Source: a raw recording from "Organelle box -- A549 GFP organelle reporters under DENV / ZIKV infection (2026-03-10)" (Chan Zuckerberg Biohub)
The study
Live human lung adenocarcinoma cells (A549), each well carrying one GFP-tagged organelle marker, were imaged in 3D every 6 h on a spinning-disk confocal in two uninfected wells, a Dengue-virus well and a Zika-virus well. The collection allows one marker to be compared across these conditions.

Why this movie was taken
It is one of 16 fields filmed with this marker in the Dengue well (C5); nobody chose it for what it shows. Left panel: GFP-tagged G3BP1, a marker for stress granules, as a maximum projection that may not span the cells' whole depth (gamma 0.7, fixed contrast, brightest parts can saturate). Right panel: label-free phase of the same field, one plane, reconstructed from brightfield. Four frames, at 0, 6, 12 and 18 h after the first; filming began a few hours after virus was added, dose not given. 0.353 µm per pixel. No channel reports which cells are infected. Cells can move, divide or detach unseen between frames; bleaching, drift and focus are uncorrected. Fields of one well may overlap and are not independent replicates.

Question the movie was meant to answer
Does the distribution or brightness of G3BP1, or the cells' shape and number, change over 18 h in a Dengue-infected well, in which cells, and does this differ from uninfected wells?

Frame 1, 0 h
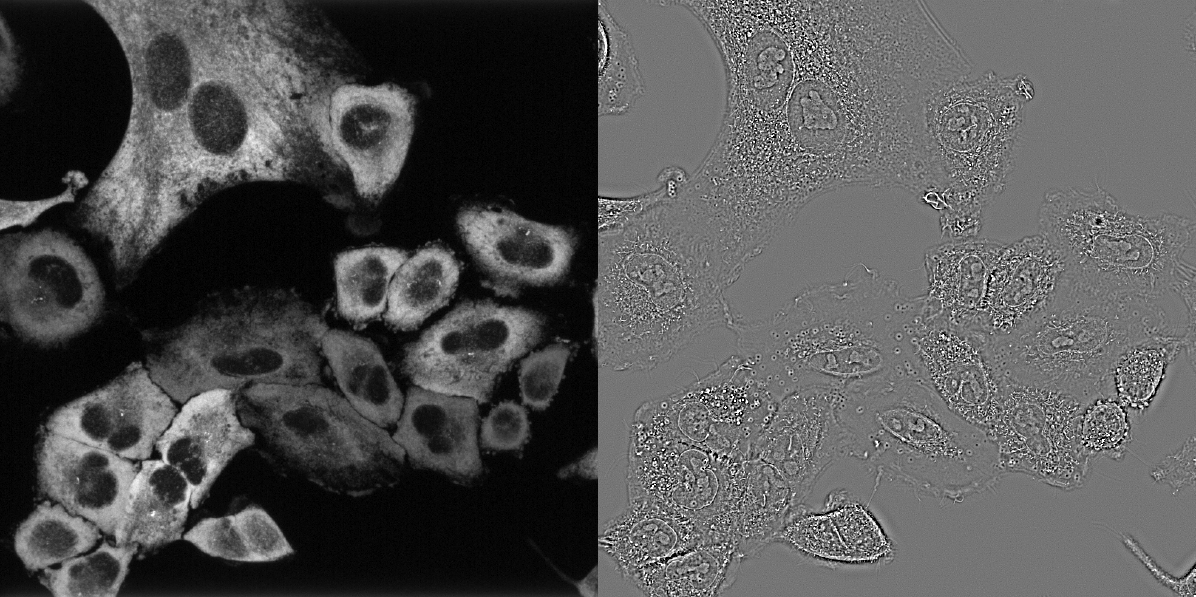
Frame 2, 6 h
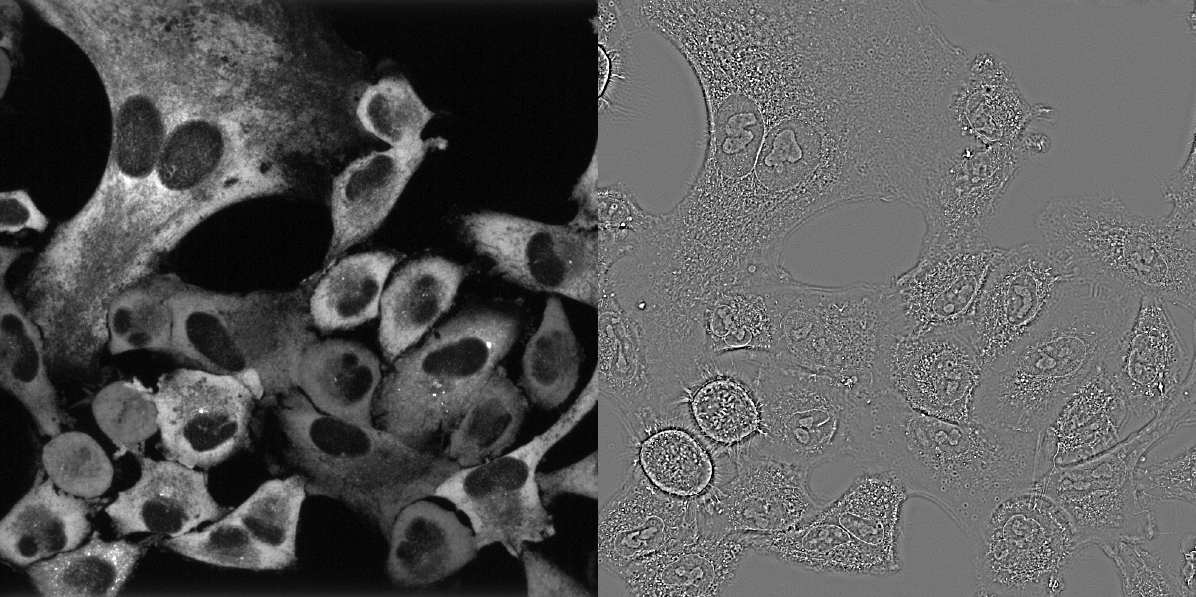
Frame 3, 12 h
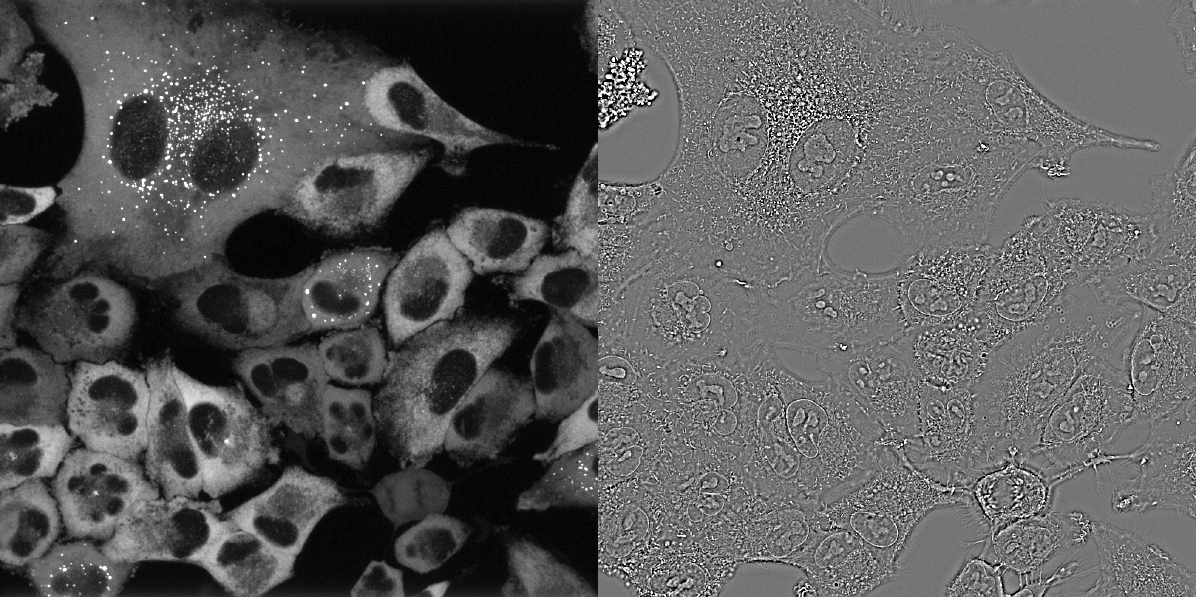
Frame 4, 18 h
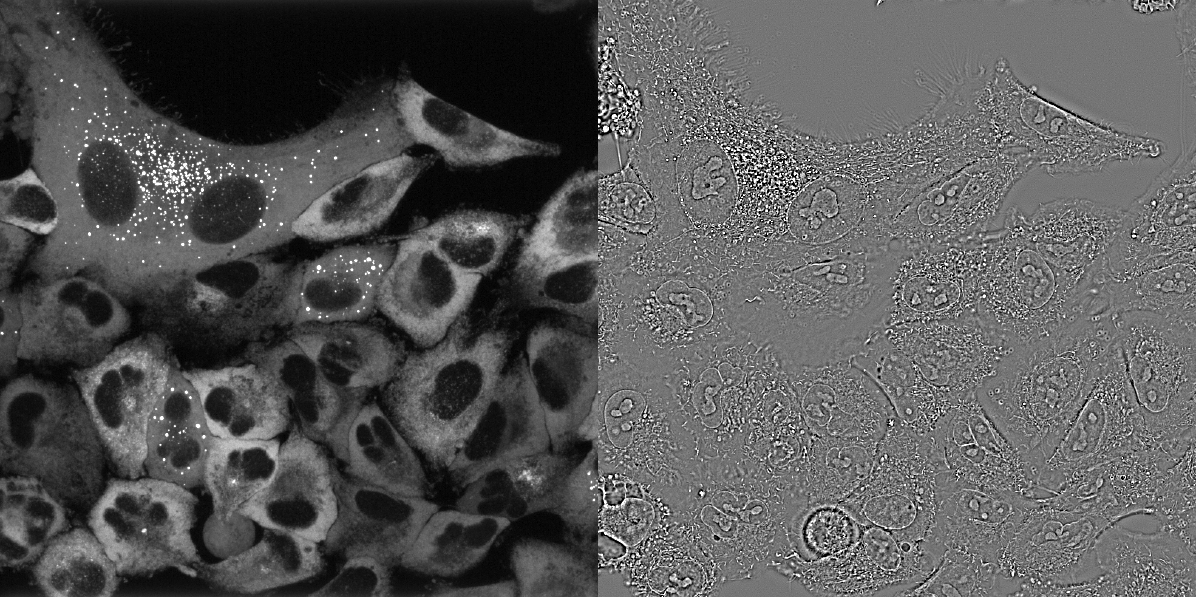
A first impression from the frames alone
The giant cell swaps a fibrous G3BP1 pattern for many small round condensates in a smooth pool, still present 6 h later. Frames: at 6 h the giant cell's G3BP1 is uneven and fibrous with no bright foci. At 12 h it holds hundreds of small, round foci, and the pool between them is smooth. At 18 h both features remain. The texture loss and the condensation fall in the same 6 h interval. Established: stress granules form on mRNA released from polysomes, and RNase L activation in A549 cells gives small round G3BP1 bodies while destroying host mRNA (PMC7008361). Inference: loss of fine texture throughout the cytoplasm, including regions with few foci, suggests a cell-wide loss of the structure that G3BP1 was bound to or excluded by, such as mRNA, polysomes or ER. Smallness, roundness and persistence lean toward RNase L bodies, but do not prove them. If it holds, pool texture could be a label-free-of-antibody readout of mRNA decay in live cells.

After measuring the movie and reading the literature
G3BP1 smooths as granules appear, not always
In a giant cell from a dengue-treated well, the evenly spread part of the protein G3BP1 lost its streaky pattern in the same six hours that some 200 bright G3BP1 granules appeared, but only two of six granule-forming cells followed over time clearly did this.

The general claim has failed its main available test: of six foci-forming cells I could follow from before to after, two lost the texture of their remaining G3BP1 clearly, two gave mixed results and two did not. The tests of cause (infection marker, poly(A) FISH, knockouts, emetine, faster imaging) cannot be run here.

A549 cells answer flavivirus double-stranded RNA with PKR-driven stress granules or with RNase L bodies, both of which gather G3BP1. The first reader noticed that in a giant binucleate cell the G3BP1 outside the foci also changed, from streaky to smooth.

For this cell the pixels support it. Local contrast of the pool was 0.130, 0.138, 0.054 and 0.043 at 0, 6, 12 and 18 h while its median brightness barely moved; saturated foci numbered 0, 3, 194 and 169. Defocus alone is unlikely: copying the loss would need a 3-4 px blur, which lowers nuclear-edge slope to 0.10-0.12, whereas measured slopes were 0.15-0.20 at 12 h (few usable rays) and 0.19-0.28 at 18 h. The maximum projection remains a possible contributor because the stack's depth coverage is unknown.

The second clear case is a large cell in the Zika well, 0.120 to 0.084, 0.075 and 0.076. Foci recur in all three other infected fields and in neither of two uninfected ones. But a DENV_8 cell filled with foci kept its grain, 0.117 to 0.124, the two other dengue fields show only a non-significant patch difference (p 0.16), and some mitotic or uninfected cells look smooth without foci.

What is seen is that, in two large cells, foci onset and pool smoothing fall in the same 6 h interval. What is inferred is that G3BP1 was held on polysomes or ER and was set free. Organelle remodelling is a serious alternative. RNase L bodies are favoured only slightly: the literature places them in dengue-infected A549 cells, yet the reported rise of nuclear G3BP1 after RNase L activation is absent here (0.33-0.34 before, 0.21-0.30 after), and saturation prevents judging size or roundness.

The archive reports no result. The foci are known, nearest in PMC9651596, opened at passages. I found no report of the pool's smoothing in my searches or the passages read. Its use as a readout of mRNA decay is not supported; at most it may mark a subset of cells. Minute-scale imaging with poly(A) FISH in RNase L and PKR knockouts would decide.

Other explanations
1) Projection, focus or thickness. A maximum projection can smooth texture if the cell thickens or more planes enter it, and depth coverage is unknown; the raw stack is not available, so this cannot be excluded. Against: edge slopes not reduced at 18 h, stronger phase texture, a second cell at another time. For: reduced edge slope in one nucleus at 12 h with few rays, slight fall in no-foci patches. About 17%. Averaging, bleaching and display gamma do not explain it: relative contrast was measured on linearised single frames. 
2) ER/mitochondrial remodelling during infection changing where G3BP1 is excluded; phase shows granules gathered between the nuclei at 12-18 h. About 30%, can coexist. 
3) Depletion of the pool into foci: pool median barely changes, 0.248 to 0.237. About 5%. 
4) Ordinary variation: mitotic and some dim uninfected cells look smooth; uninfected patches reach 0.052 at the 5th percentile. Smoothness alone is not specific. About 8%. 
5) Canonical PKR/eIF2alpha stress granules rather than RNase L bodies: about 40%; would also empty polysomes.

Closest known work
NEAREST: PMC9651596 (opened at passages): about half of DENV2-infected A549 cells activate RNase L and many form RNase L bodies; G3BP1 N/C rises after poly(I:C). Same virus and cell line, fixed cells; the passages read report no texture of the remaining G3BP1, and the nuclear shift is not seen here. 
PMC7008361 (opened at passages): small spherical G3BP1 RNase L bodies after poly(I:C), live imaging, eGFP-G3BP1 FRAP in A549; no virus; no pool texture in the passages read. PMC10830107 (opened at passages): RLBs v SGs; SGs in 10% of ZIKV-infected A549 cells. PMC8177694 (opened): cell-to-cell heterogeneity of RNase L in DENV A549. PMC11234502 (review, opened at passages): RLBs in DENV, ZIKV, WNV infection. PMC10312499 (opened at passages): polysome collapse and mRNA condensation fluidise cytoplasm; measures tracers, not G3BP1 texture. PMC13336449 (opened at passages): sfRNA and RLBs. Not opened: PMC7307175, PMC6613768, PMC13426940. 
LEFT AS NEW: only the within-cell smoothing of the non-granule G3BP1 in some cells; the foci are known.

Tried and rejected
Went against the reading: no texture loss in 2 of 6 tracked cells and mixed in 2; tile test in ZIKV_9 showed no difference and slightly the reverse (0.107 v 0.095 at 6 h, 0.084 v 0.073 at 12 h); single foci-rich patches as rough as 0.12-0.14, including 0.129 within the ZIKV giant cell itself; a DENV_2 foci cell at 0.093, close to foci-free cells at 0.096-0.115; N/C did not rise. 
Rejected as faulty: a check nuclear-edge test (wrong mask); a check hand boxes (0.124 v 0.218, p 0.0006; many on nuclei, edges or background); comparison boxes in a check and polygons M none A, U dim2, U big2 in a check that cross borders; frame-wide spot counts and box counts (113, 92, 254, 208) that include texture grains and neighbours, replaced by; foci size and eccentricity as an RLB/SG test. Regions in a check are small and hand drawn.

